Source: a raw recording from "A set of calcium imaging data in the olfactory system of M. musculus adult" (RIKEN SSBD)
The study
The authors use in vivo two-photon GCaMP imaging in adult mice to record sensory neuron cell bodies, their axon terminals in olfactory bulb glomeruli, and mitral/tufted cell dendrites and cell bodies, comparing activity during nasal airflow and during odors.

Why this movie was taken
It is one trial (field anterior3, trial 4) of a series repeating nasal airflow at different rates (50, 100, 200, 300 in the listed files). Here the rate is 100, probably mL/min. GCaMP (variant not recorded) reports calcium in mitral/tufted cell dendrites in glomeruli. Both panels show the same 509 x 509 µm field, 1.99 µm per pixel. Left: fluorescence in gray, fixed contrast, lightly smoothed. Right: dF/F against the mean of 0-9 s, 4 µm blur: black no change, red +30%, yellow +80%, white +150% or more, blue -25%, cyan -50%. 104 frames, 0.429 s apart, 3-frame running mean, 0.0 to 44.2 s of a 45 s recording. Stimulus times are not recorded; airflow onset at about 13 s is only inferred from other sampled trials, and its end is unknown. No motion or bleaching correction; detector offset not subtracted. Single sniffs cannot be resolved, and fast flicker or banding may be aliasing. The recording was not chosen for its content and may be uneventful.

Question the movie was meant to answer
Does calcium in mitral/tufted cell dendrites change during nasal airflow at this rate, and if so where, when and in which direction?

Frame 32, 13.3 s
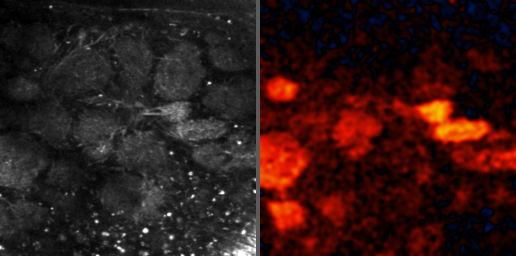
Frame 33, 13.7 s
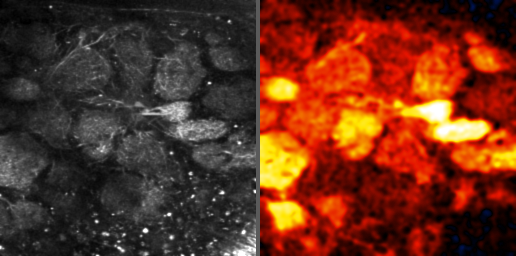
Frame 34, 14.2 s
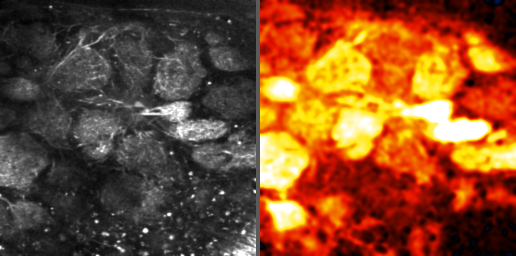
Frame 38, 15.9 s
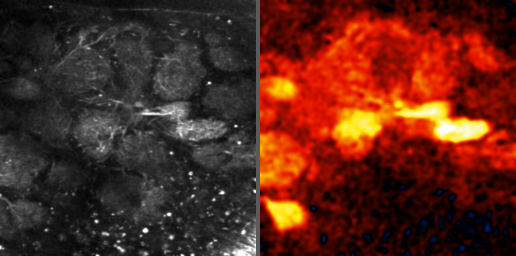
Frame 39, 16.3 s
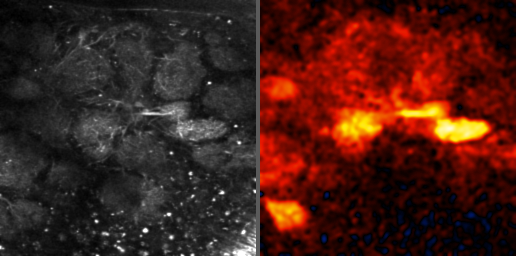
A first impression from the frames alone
The airflow response looks like two separable parts: a phasic surge in most glomeruli and a tonic plateau in very few. Frames: calcium surges in most tufts and collapses between about 15 and 17.6 s, while the outer glomerulus falls just as quickly but only to about 40-50% above baseline. It stays between about 30 and 50% until about 23 s and then drops within about a second. Its partner started together with it and has no comparable plateau. The notes report that half the rate gives a similarly large first peak without a plateau, and that higher rates give larger plateaus in more glomeruli. Inference: the surge may report an onset event that hardly depends on rate (first sniff, pressure step, bolus of residual odor, arousal), while only the tonic part encodes flow. The mean response would then hide the rate code. GCaMP saturation at the peak could also flatten the rate dependence.

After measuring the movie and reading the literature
First surge ignores airflow rate; sustained signal tracks it
In one field of a mouse's smell center, the sustained activity during nasal airflow rose with every step in flow rate in all 12 regions measured, while the height of the first burst changed by 10% or less in 9 of them.

What is missing comes first: no valve, flow or breathing trace comes with these files, so an identical puff at every flow setting cannot be excluded, and the cause is untested. A model with two independent added parts was tested and failed in the glomerulus that prompted the claim.

When nasal airflow starts, mitral/tufted dendrites across this field brighten together. The outer glomerulus reaches about +206% at 14.6 s, falls to about +36% by 18.5 s, holds at 30-48% until about 23.6 s, and is at baseline by about 25 s. Its plateau, 0.384, is about twenty times its largest null value. Its partner peaks equally but keeps only 0.15. Eight of twelve regions hold a detectable plateau at rate 100, the same eight in all three trials, but only one reaches 0.3.

Across seven movies, the plateau rises with every rate step in 12 of 12 regions. The peak at 300 is within 10% of the peak at 50 in 9 of 12; G, L and J grow by 19-65%. The number of regions sustaining 0.3 or more goes from 0 to 1, 6 and 9. Against a strictly constant surge, its area over 13.3-16.7 s is larger at 200-300 than at 50 in 12 of 12. Only peak height is nearly constant.

Surge widths at 50 and 100 match in A and G, and onset times show no trend with rate. This disfavours a pocket of stale odor, and saturation as the whole story; saturation may contribute at higher rates. Display clipping was checked using pixels that never clip, and the flat peaks remain. The three-frame mean could hide a brief rate-dependent spike, but not make a ten-second plateau.

Peak and plateau do not scale together, and a decay to zero fits the outer glomerulus worse than a decay to a floor in 6 of 6 movies at 100-300. Yet a fixed surge plus a step at onset gives R2 of only 0.71-0.79 there at 200-300, the decay slows with rate, and the sustained map resembles the surge map (rank correlation 0.94-0.99). I therefore infer one response adapting to a flow-dependent level rather than two summed channels.

The nearest paper opened, PMC3027679, shows rat units firing less at low flow without odor and levelling off at high flow. What is left is the onset versus sustained contrast within one glomerular field. The probable source, Iwata et al. 2017, was not readable, and its Fig. 1E probably shows this series. All data are from one field, with single trials at 50 and 300.

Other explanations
1. Delivery artefact, about 0.25: pressure stored behind a closed valve, or controller overshoot, giving the same initial puff at every setting. For: equal height, timing and (50 vs 100) width; PMC8691435 diverts its airstream to avoid an initial spike. Against: nothing in these files. Not excluded.

2. Saturation of indicator or neurons as main cause, about 0.15. For: strongest glomeruli are flattest, weak J, L and G grow, and the additive step is missing at the peak. Against: a ceiling should widen the surge, yet widths at 50 and 100 match; H and I peak at only about 1.0-1.3 and still vary 10% or less between 50 and 300. May contribute at 200-300.

3. Bolus of residual odor cleared by volume, about 0.05: width and arrival should shorten with rate; they do not.

4. Arousal: unlikely for the glomerulus-specific graded plateau; untested for the surge.

5. Processing or excerpting: the 3-frame mean at 0.429 s could hide a rate-dependent spike shorter than about 1 s and blurs onsets; it cannot make a 10 s plateau. Display clipping was tested and does not create flat peaks. The detector offset lowers all dF/F values. Slow ripples at 200-300 may be aliased breathing and are not interpreted. Out-of-focus light contaminates weak regions ('bg' rises 0.36-0.60). Motion and bleaching rejected for A.

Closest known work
NEAREST OPENED: PMC3027679, rat mitral/tufted units with deodorized nasal air. 12 of 45 cells (27%) were air-sensitive; mean rate was lower at low than basal flow (24 vs 41 Hz), with no difference between basal and high. Same: output depends on flow without odor and levels off. Different: spikes, respiration-patterned air, no onset versus sustained split. Left as new: within one glomerular field, height of the first surge nearly constant in 9 of 12 regions while the sustained level rises in 12 of 12. This may already be plotted in the unread source.

PMC8691435 (opened): honey bee glomeruli under low and high clean airflow; responses are called tonic and grow with flow in activated glomeruli. Different: insect, no rate-invariant onset in the passages read.

PMC13116878 (opened): cites Carey 2009 and Iwata 2017 for airflow responses in about 50% of glomeruli, amplitude varying by glomerulus. No rate-dependent time course in the passages read.

PMC7198493 (opened): mechanical puffs excite mouse receptor neurons; a mechanism lead only.

PMC8007577 (opened): LFP and breathing; cites Oka 2009. Oka 2009, Grosmaitre 2007, Connelly 2015 and Carey 2009 were not opened.

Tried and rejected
- Colour-panel reading of peaks: clips at +150%; replaced by the linearised gray panel, then repeated on never-clipped pixels.
- Single exponential to zero: rejected for A at 100-300; adequate in C at two rate-100 trials and B at 200_2 and 300.
- Fixed surge plus step from onset: rejected for A.
- Odor bolus cleared by volume: disfavoured.
- 'Surge hardly depends on rate': kept for peak height in 9 of 12 regions only; early area grows at 200-300 in 12 of 12.
- 'Plateau in very few': true only for large plateaus at 100 (1 of 12 at 0.3 or more); 8 of 12 are detectable. Peak-plateau rank correlation is 0.64-0.80 at 100 and 0.94-0.99 at 200-300, so the two maps are not independent.
- Region 'bg' is not a clean background.

